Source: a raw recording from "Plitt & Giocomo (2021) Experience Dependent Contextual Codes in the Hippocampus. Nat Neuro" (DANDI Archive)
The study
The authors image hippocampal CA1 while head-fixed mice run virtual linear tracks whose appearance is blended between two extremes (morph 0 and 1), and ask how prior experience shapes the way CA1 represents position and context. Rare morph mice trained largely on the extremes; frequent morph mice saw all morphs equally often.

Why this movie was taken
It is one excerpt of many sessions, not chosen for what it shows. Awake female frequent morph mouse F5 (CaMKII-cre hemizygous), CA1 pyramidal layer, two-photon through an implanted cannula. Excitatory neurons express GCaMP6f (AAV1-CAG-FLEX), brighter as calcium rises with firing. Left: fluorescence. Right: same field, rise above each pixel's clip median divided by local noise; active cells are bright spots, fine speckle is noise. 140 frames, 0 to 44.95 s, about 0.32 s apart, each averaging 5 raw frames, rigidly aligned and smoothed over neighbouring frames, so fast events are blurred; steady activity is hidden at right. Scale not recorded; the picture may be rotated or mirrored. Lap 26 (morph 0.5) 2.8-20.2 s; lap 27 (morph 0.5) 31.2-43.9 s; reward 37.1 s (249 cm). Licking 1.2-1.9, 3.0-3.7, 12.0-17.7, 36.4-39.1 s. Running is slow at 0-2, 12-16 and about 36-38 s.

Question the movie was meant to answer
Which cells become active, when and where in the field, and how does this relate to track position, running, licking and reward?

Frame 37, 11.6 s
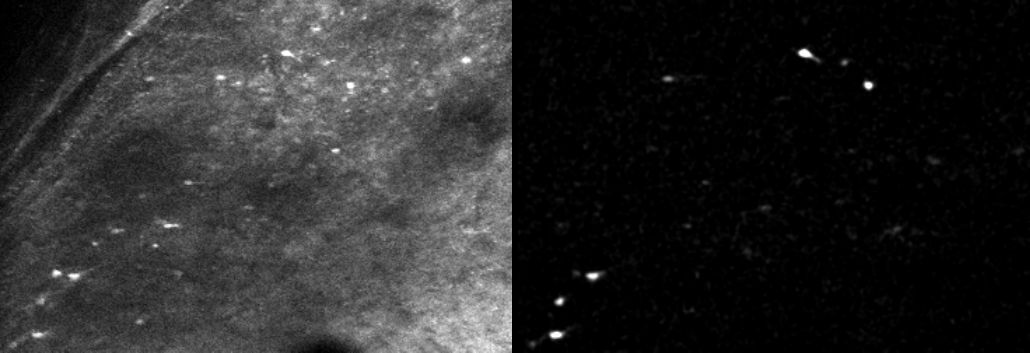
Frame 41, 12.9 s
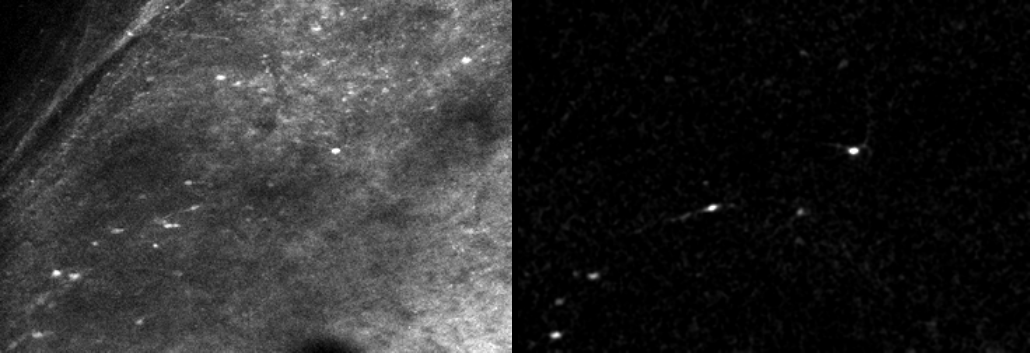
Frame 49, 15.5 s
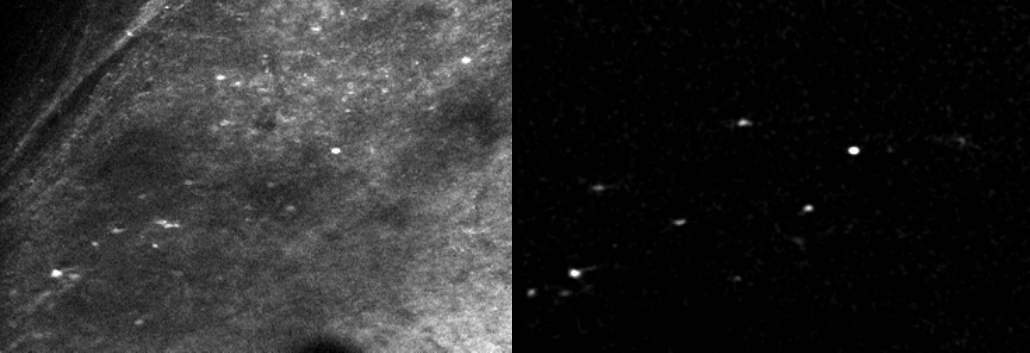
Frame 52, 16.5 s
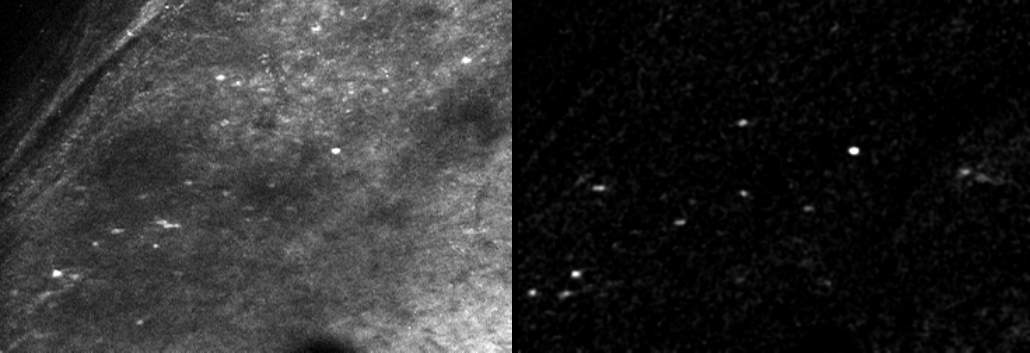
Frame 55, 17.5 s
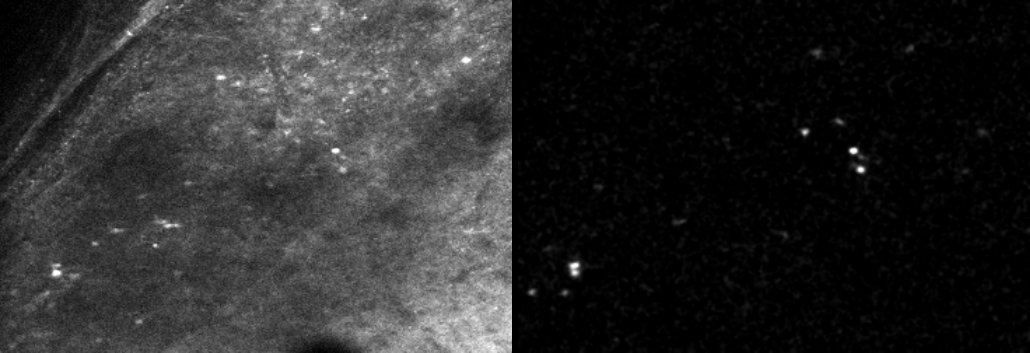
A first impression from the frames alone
A barely visible cell in lap 26 returns much brighter after reward in lap 27. The weak spot seen at 11.3-11.6 s, which the notes could not assign to a soma or dendrite, lies at the same site in the close-ups as the 'top cell' that is bright at 38.5-39.8 s. It is also faintly visible at 12.9, 13.9 and 34.3 s. The notes did not link these events. The late bright, compact signal suggests a soma. The two main episodes may fall at broadly similar track positions, shortly before and after the 249 cm reward site plus some running, but exact positions were not read from the frames. Inference: one place field whose gain rose after reward, or a separate reward or renewed-running response added to a weak field. A small focal change could also alter brightness, although neighbouring steady cells look stable.

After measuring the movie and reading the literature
Same CA1 cell fires more after reward
One hippocampal cell fired short bursts on a lap without recorded reward and a much longer, stronger burst just after reward on the next lap, but the mouse also stayed far longer near that spot, so these two laps cannot show that reward raised the response.

What cannot be tested comes first: whether reward caused the change. The clip has one lap with recorded reward and one without, and the whole session was not available.

The reader correctly linked the faint spot in lap 26 with the bright cell in lap 27. Five of five episodes share a centroid within 0.6 px, and a dim, roughly 9 px soma lights up in place. Peak dF/F rises from 0.31 to 0.65, an underestimate because clipping trims only lap 27. Steady spots and background hold, although texture correlation was slightly lower in lap 26.

Lap 26 was not barely active. It has events of 11 and 9 sigma, placed at about 283-293 and 324-327 cm once smoothing is undone. The lap 27 burst starts at about 249-250 cm, 0.25-0.6 s after reward, and comes in two waves.

A rise in place-field gain is not needed. The mouse spent 3.28 s at 247-262 cm in lap 27 against 0.44 s in lap 26. A dwell-weighted place field with one fixed gain fits nearly as well as one with separate gains, and predicts the lap 26 peak within about 1-4 sigma. It does not get everything right. The cell was silent at 247-275 cm in lap 26 and fired more than 1 s later, too long for indicator delay, and the second lap 26 event is left over. Some spatial tuning is plausible, as this cell's peak positions agree better across laps than those of the other four or five sites strong in both.

Reward is not isolated from licking, near-standstill and renewed running. It remains possible: this cell is among 3 of 58 sites that were quiet before and strongly active after reward. Against it, in another session of this mouse the matched site showed no response after four of four rewards, though cell identity there is uncertain. Licking matches only part of the activity.

Averaging five raw frames, smoothing and clipping alter timing and size but did not create the event or its direction; rigid alignment moved at most 1.2 px. The 45 s excerpt is the real limit: picking two laps can make ordinary variability look like an effect.

The source paper could not be opened. A later study from that laboratory reports population-level stronger firing after reward than omission, and large solitary CA1 transients are also known. What is left is one example of a known kind of behaviour, cause unresolved.

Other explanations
1. One place field whose gain rose after reward (about 5%, lowered). Against: letting gain differ by lap hardly improves the fit at 0.2-1 s lag (0.809 vs 0.797, 0.808 vs 0.807, 0.832 vs 0.830; 0.796 vs 0.772 at zero lag). In the shared bin 275-300 cm mean z is 8.7 and 8.2, the latter decaying calcium. The burst also begins at the reward, so there is no earlier post-reward lap to compare.

2. Reward response or reward-relative firing (about 20%). For: onset 0.25-0.6 s after reward; the target is one of 3 of 58 active sites above 6 sigma at 37.4-40.5 s but below 3 sigma at 35-37 s. Against: activity in lap 26 and before reward; 0 of 4 reward responses at the uncertain matched site.

3. Lick or stop-and-restart signal (about 12%). For: the second lap 26 event begins about 0.9-1.3 s after lick onset at 12.0 s, the lap 27 burst about 1.1 s after lick onset at 36.4 s; the second wave rises as speed recovers. Against: the first lap 26 event precedes licking, and lick bouts at 1.2 and 3.0 s have no response (2 of 4 bouts fit).

4. Focus, motion or display artefact (about 3%). Against: steady spots and fixed centroid. For: texture correlation slightly lower in lap 26. Clipping shrinks, not creates, the difference.

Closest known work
Nearest: PMC12229899 (opened; Sosa, Plitt, Giocomo 2025). Same: CA1 two-photon imaging in virtual tracks; reward-relative cells as a population fire more after reward than omission, while some follow the speed profile. Different: many trials, speed-warped comparison and GLM; here one cell, two laps, and lap 26 is not known to be a programmed omission. Left as new: only this one example.

PMC12483510 (passages). Same: lap-by-lap CA1 transient amplitudes; large solitary transients frequently occur without forming fields. Different: not about reward on a single lap.

PMC8137926 (passages). Same: trial-to-trial CA1 field shifts, many backward. Different: familiarisation to a new track.

PMC9636178 (abstract only): losing reward expectation lowers field reliability.

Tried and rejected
Defocus or drift: not supported by steady spots and centroids. Bleed from the club-shaped cell or the cell at (340,75): footprint separate and compact. Smoothing as the source of the post-reward onset: undone, onset stays in frame 117. Need for a gain change: one-gain and two-gain models compared, no clear need. My earlier suggestion that calcium lag could shift position by tens of cm is withdrawn: it would need over 1 s. My earlier use of '93% of 58 sites change twofold' is dropped, since most were active in one lap only. Field-wide reward burst: 6 of 102 event onsets at 37.1-38.2 s, not clearly above other bins. Matching in 320 failed; in 313 it is uncertain. PMC6274227 was an unrelated paper.

